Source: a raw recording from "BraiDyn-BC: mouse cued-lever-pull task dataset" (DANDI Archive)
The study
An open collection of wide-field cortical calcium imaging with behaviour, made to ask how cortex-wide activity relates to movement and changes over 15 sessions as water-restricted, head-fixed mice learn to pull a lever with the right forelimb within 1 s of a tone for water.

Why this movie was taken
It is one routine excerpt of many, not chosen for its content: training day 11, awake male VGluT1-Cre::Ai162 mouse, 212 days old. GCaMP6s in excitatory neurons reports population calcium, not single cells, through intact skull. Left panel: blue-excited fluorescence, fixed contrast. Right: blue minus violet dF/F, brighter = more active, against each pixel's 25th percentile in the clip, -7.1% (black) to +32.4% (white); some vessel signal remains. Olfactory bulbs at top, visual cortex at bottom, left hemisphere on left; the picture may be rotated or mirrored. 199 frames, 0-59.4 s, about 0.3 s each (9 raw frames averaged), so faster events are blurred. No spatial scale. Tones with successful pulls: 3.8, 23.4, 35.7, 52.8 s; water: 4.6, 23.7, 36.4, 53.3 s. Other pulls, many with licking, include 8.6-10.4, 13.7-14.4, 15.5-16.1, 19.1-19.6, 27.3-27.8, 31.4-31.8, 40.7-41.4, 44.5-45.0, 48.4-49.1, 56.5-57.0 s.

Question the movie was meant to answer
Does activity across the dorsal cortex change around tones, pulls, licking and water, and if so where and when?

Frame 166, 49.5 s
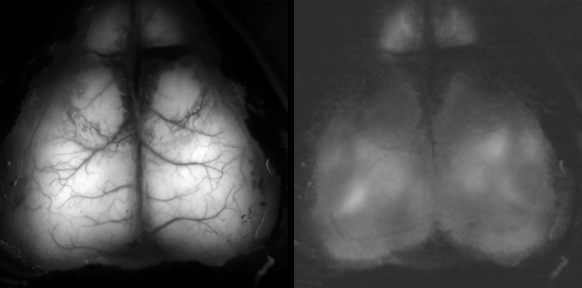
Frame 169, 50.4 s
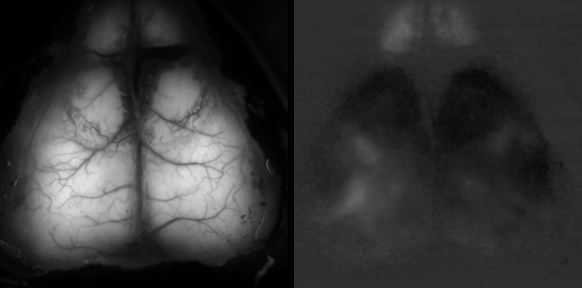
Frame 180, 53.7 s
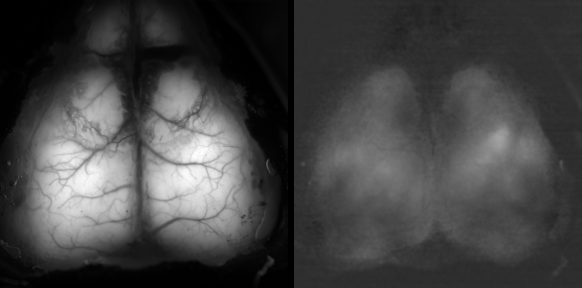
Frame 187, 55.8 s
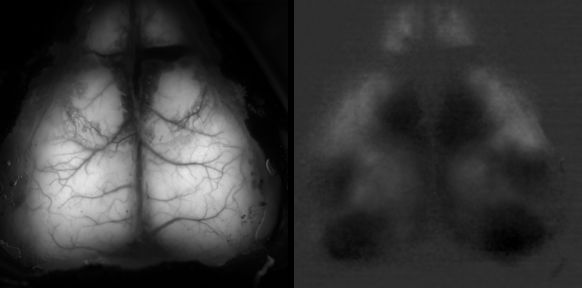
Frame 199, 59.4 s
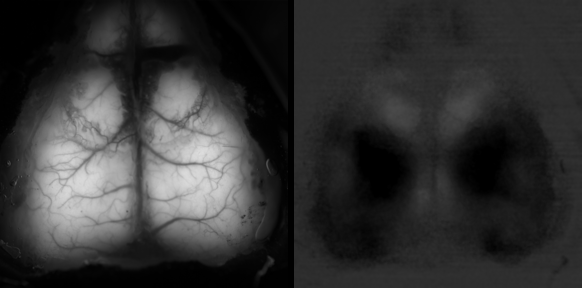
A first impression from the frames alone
Two opposite endings of a limb phase, distinguished by the anterolateral frontal rim and perhaps by reward. Frames: after reward the rim stays or becomes raised while medial frontal cortex sinks (8.4, 28.8, 55.8, and still at 57.6 s). At 1.5 and 16.8 s the reverse holds: compact anterolateral frontal areas are the deepest lows while limb cortex is strongly active. Notes: rim elevation followed all four rewards and was weaker after some unrewarded pulls, with no spout licks recorded while it rose. Established: anterolateral frontal cortex contributes to licking and orofacial control in mice. Inference: the ending may carry outcome or consummatory state, such as swallowing, grooming the mouth or preparing another lick.

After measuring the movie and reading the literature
Side-frontal cortex rises after drinking in one mouse
In one mouse, 7 of 8 water rewards were followed about three seconds later by higher activity along the outer front edge of both hemispheres than in the inner frontal area, against 3 of 32 unrewarded lick bouts, but this link to reward was not found in the other mice.

What could not be tested comes first. No face or paw video was available, so the cause is unknown. Reward selectivity failed in both other mice that could be tested. The claim is therefore limited to one mouse.

When this mouse drinks, the cortex passes through a sequence. Medial frontal cortex is active before and at the pull; limb cortex stays bright through licking; as licking stops, frontal cortex goes dark; then a bilateral anterolateral band brightens beside low medial cortex (average maps). Rim minus medial signal peaks at 7.5-12.3 dF/F points after 4 of 4 rewards, 2.8-3.6 s after water. The rim rises after the last lick in 4 of 4 rewarded bouts, by 3.3-12.6 points; in 10 unrewarded bouts it falls in 8 and rises slightly in 2.

The "two opposite endings" do not hold. Anterolateral lows are real at 1.5 and 16.8 s, but also appear at the end of rewarded drinking, at 54.6 and 38.7 s. One ending, with an added rim phase that usually follows water, fits better. Medial cortex is equally low after unrewarded bouts, and the rim alone is highest during an unrewarded pull at 13.8 s. Only the contrast, at that delay, is distinctive.

Across three clips of this mouse, 7 of 8 rewards are followed by an index above 6.5, against 3 of 32 unrewarded lick bouts. Day 3 images closely match the main movie; day 6 is weak after its only reward and shows a strong unrewarded case. Rewarded bouts exceed long unrewarded bouts (9.0 v 3.6, 6 v 8), but seven of those eight are from day 6, so session is confounded with reward. In the two other clips the rim alone is not significant (p = 0.065). Mouse #53 has a lower rim after reward than after unrewarded licking, and #130 shows no clear difference.

I favour a mouth or hand-to-mouth phase once the tongue leaves the spout, at about even odds. The strip roughly fits published tongue-jaw and oral-manual cortex, without atlas registration here. The end of any long bout, a reward signal, and residual blood flow remain open.

The nearest paper is the source, which reports fast medial recovery and slightly raised primary motor and somatosensory activity after reward. What is left is the separate rise after the last lick. Nine searches of openly licensed papers found no match, which is a limited search. The jaw, tongue and forepaw tracking already in the dataset would decide it.

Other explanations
1. End of a long lick or lever-hold bout, whatever the outcome (about 25%). For: in main every rewarded bout (1.3-2.3 s) is longer than every unrewarded one (0.3-0.6 s), and limb activity is higher (22.6 v 14.4, p = 0.024), so main alone cannot separate them. Against: 7 of 8 long unrewarded bouts in the same mouse stay at 0.6-4.5, one reaches 8.0. Seven of those eight come from day 6, whose own reward response was weak, so session and reward are confounded. 
2. Outcome or value signal free of movement (about 10%). For: follows water. Against: 3 of 32 unrewarded bouts reach the level; no selectivity in mouse #53 (maximum 3.5 rewarded v 3.7 unrewarded). Not testable without video. 
3. Preparing the next pull or lick (about 5%). For: pulls follow at 8.6, 27.3, 40.7 and 56.5 s. Against: the index is strongly negative before or at several pulls (22.8, 35.7, 48.3 s). 
4. Blood flow or optics (about 10%). Against: bilateral, no image motion. Not excluded: the raw blue signal also contains blood-flow effects and violet images are not supplied, so its agreement is not a full test.

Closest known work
Nearest opened: PMC12307678 (opened, parts): same dataset; MOs recovers fast, MOp and somatosensory areas stay slightly raised after reward. Left as new: a separate bilateral rim rise after the last lick, and its contrast with unrewarded bouts, in one mouse. 
PMC13104950 (opened, passages): lateral oral-manual area is delayed and sustained during ingestion, and active while hands are at the mouth. Same candidate area; differs in being spiking during food handling. 
PMC12136752 (opened; only the abstract was available): rostral forelimb-orofacial area in food handling; no water or wide-field comparison there. 
PMC6859494 (opened, passages): locates tongue-jaw motor cortex and its licking role; nothing on the time after drinking in passages read. 
PMC8285666 (opened, passages): wide-field tongue-jaw and ALM activity and suppression before licking, not after reward. 
PMC7332290 (opened, passages): wide-field licking task; ALM best predicts trial outcome; no post-lick rim contrast seen. 
PMC8856656 (opened, passages): reward-responsive cells in M1 within 2.5 s of the first rewarded lick; cellular, no rim. 
PMC9833054 (opened, passages): rewarded and nonrewarded water reaching with wide-field imaging; no matching result seen.

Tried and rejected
Results against the reading: 
- Rim alone in the two other clips of this mouse is not significant: rewarded v unrewarded 4.6 v 0.5, p = 0.065; v long unrewarded p = 0.18; water-shuffle p = 0.15. Only the index passes (p = 0.007, 0.044, 0.0035), with 2 rewarded bouts. 
- Mouse #53 (3 rewarded, 5 unrewarded bouts): no index difference, and lower rim after reward (p = 0.036). Other mice pooled: mean index 2.7 v 1.1 (p = 0.048) but maximum 3.6 v 3.5 (p = 0.70). Water-shuffle there is p = 0.0035 for the index, 0.14 for the rim; this shows timing to water, not selectivity over licking. ROIs in other mice were placed by hand. 
- A full circular shift in main gives p = 0.01, limited by neighbouring shifts; shuffles at distant shifts give no case in 2000, but samples are autocorrelated. 
- Moving the rim ROI 12 px inward gives two unrewarded bouts at or above the lowest rewarded value; in several smaller shifts the highest unrewarded bout slightly exceeds the lowest rewarded one. 
- Many ROIs and windows were chosen after seeing the clip; p values are descriptive. 
Onset-aligned comparison includes the next pull and was not used. 
Processing: 0.3 s averaging blurs timing and slow GCaMP6s delays it, but decay alone cannot make a new rise (4 of 4). The 25th-percentile baseline sets zero, not the time course. Damping of dim pixels weakens the edge and should not create it. The clip is a one-minute excerpt, so frequency over the session is unknown. Wide-field signal cannot localise the source in depth.

